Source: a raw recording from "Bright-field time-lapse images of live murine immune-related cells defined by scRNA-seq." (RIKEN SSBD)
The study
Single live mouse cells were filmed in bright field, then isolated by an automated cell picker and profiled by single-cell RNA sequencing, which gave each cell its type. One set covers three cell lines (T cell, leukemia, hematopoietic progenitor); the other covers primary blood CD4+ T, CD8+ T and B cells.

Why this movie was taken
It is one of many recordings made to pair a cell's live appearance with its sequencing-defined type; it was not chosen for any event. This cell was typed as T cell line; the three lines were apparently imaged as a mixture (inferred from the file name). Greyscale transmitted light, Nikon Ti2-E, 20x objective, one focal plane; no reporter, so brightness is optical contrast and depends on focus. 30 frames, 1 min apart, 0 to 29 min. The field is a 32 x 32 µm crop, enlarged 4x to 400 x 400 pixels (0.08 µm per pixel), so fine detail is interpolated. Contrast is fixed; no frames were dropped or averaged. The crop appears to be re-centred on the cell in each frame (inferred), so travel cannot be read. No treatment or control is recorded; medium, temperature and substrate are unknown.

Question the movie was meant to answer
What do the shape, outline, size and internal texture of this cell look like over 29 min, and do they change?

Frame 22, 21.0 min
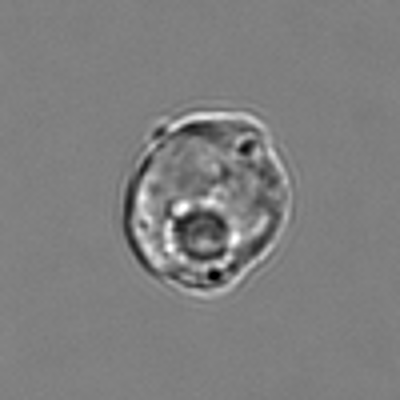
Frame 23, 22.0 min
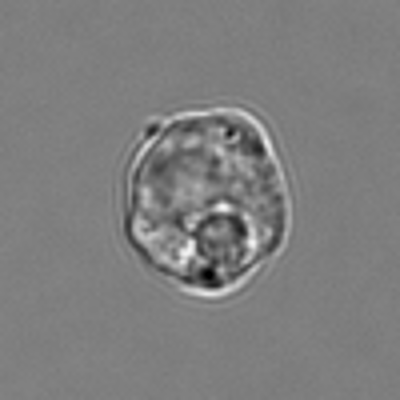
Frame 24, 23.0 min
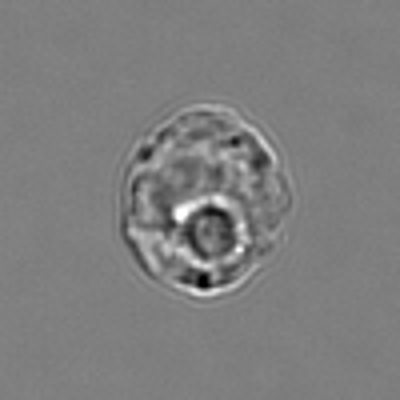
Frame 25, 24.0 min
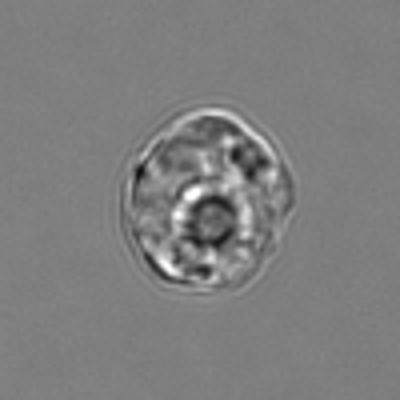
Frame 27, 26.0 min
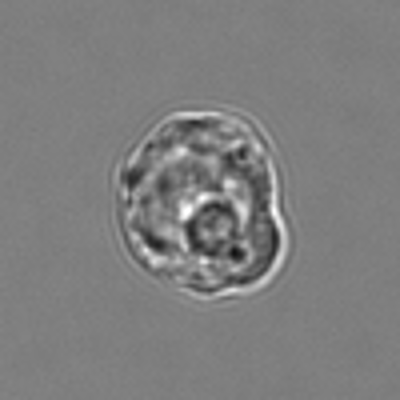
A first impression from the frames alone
Opposed movement: edge bodies go poleward on both flanks while the central compartment goes the other way. Seen: between about 22 and 25 min the bead on one flank and the shoulder granules on the other both end nearer the granular pole. The large compartment meanwhile ends nearer the cell centre, and the opposite end narrows into a dome. In-plane rotation would carry the two flanks in opposite directions along this axis, so it cannot explain this. The notes favour tilt. Inference: the pattern also fits a fountain-like flow, with cortex moving rearward at the sides and cytoplasm moving forward in the middle. Established knowledge: confined or weakly adherent cells that polarise by contractility show rearward cortical flow behind a rounded front. If this is the cause, the cell may be starting to polarise without a lamellipod. Tilt, with bead and granules at one depth and the compartment at another, is still a strong rival.

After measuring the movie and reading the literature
Inner and edge bodies briefly move opposite ways
In one episode of about two minutes in one T cell, spots near both edges moved one way while a round inner compartment moved the other, but whether the cell tilted, changed shape or began an organised flow cannot be told from these images.

The cause cannot be tested here: the movie has no depth, no cortical label and no travel, and the one test that could be run, fitting a rigid rotation, lacks power.

What is seen is one episode in one cell. This round T-line cell, about 13-15 um across, carries a bead-like body at its upper left edge, dark granules at its right shoulder and a ring-shaped compartment in its lower half. Between frames 23 and 26 the bead moved 42 px (3.4 um) and a shoulder granule 22 px (1.8 um) toward the lower end, while the compartment moved 16 px (1.3 um) the other way. The pattern occupies 2 of 7 testable one-minute steps, both adjacent. Its signs survive three reference frames and every pairing of the shoulder granules. Cropping moves everything together, so it could not produce opposite signs. No frames were averaged or dropped (record). A single focal plane, however, projects depth, so tilt could produce them. The four-fold enlargement makes fine positions uncertain, but not shifts this large.

Several measurements go against an organised flow. The granule had moved up just before and nets zero over frames 21 to 26. A dark body at the lower pole, which the first reader left out, moved away from the pole after frame 24. The compartment had been drifting since frame 7 and came back by frame 30. The top narrowed, but not beyond its width at other times, and the cell did not elongate. Independent movements would give this kind of sign pattern 30% of the time.

One measurement goes against my own preference. With the bead held at the outline, as observed, rigid rotation misfits by 4.4 px, more than 90% of simulated rotations and within the range of simulated fountain flow. So pure tilt is unlikely, and deformation or separate movement must be added. In-plane rotation alone is rejected (8.1 px), as the first reader said.

I give tilt with deformation 50%, independent movements 30%, fountain flow 12%, artefact 5%. These weights are inferences.

Five other movies contain no matching landmarks, and the landmark-free index is mostly noise, so repetition is untested.

The record reports nothing on this. The nearest paper opened, on detached Dictyostelium, shows retrograde cortical flow while surface beads stay still, so a moving edge bead is weak evidence for such flow. Cortical flow in isolated cells is already known. What is left is a single unlabelled episode of low interest. Z-stacks every 5-10 s with labelled actin would settle it.

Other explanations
1. Independent movements of separate bodies, noticed because signs matched: about 30%. For: drawing each body's movement independently gives this kind of sign pattern 30% of the time; the compartment drift began earlier; the lower body follows neither pattern. Against: bead, granule and compartment all have large steps in the same two minutes.
2. Fountain-like flow, cortex rearward and core forward: about 12%. For: signs in 2 of 7 steps; top narrows slightly; residual with bead constraint fits simulated fountain as well as anything; detached cells can show cortical flow. Against: one two-minute episode; the lower body runs up the right side after frame 24; granule nets zero over 21-26; compartment returns; no elongation; surface beads did not follow cortical flow in Dictyostelium.
3. Tracking or focus artefact as the full cause: about 5%. For: granules may merge, rings shift with focus. Against: sign survives every granule pairing and three reference frames.
4. In-plane rotation alone: rejected (8.1 px rms, errors to 23 px). Other causes: about 3%.

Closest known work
Nearest: PMC12849310 (opened, passages read). Detached Dictyostelium cells show retrograde cortical actin and myosin flow. Same: unattached or weakly attached cell, cortical flow. Differs: labelled cortex, another organism, and surface beads showed no net displacement, so our edge bead may not report the cortex.
PMC9473612 (opened, passages read): extracted Drosophila germ cells show autonomous circular cortical flows (78 of 188 cells, mean period 86 s). Same: unstimulated isolated cells, minute scale. Differs: labelled, circular and repeating.
PMC4328143 (opened, passages read): zebrafish progenitors become pear-shaped with retrograde cortical flow. Same: the proposed contractile polarisation. Differs: sustained and labelled.
PMC8253594, PMC6391022, PMC9614430 (search abstracts only; not opened): leader blebs, cytoplasm flow into blebs, theory review.
Left as new: only an unlabelled two-minute episode of opposed edge and core movement in 1 T-line cell. Nothing mechanistic is new.

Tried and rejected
In-plane rotation alone: rejected. Rigid 3D fit as a decider between rotation and flow: insufficient power in controls; the bead-constrained version disfavours pure rotation but cannot separate flow from deformation. Dense block matching: mostly noise. Re-centring: cannot create opposite signs, and signs hold in three references. Granule mis-pairing: sign holds in all four pairings. Not runnable: z-stack tracking, actin label, net travel in the uncropped recording.

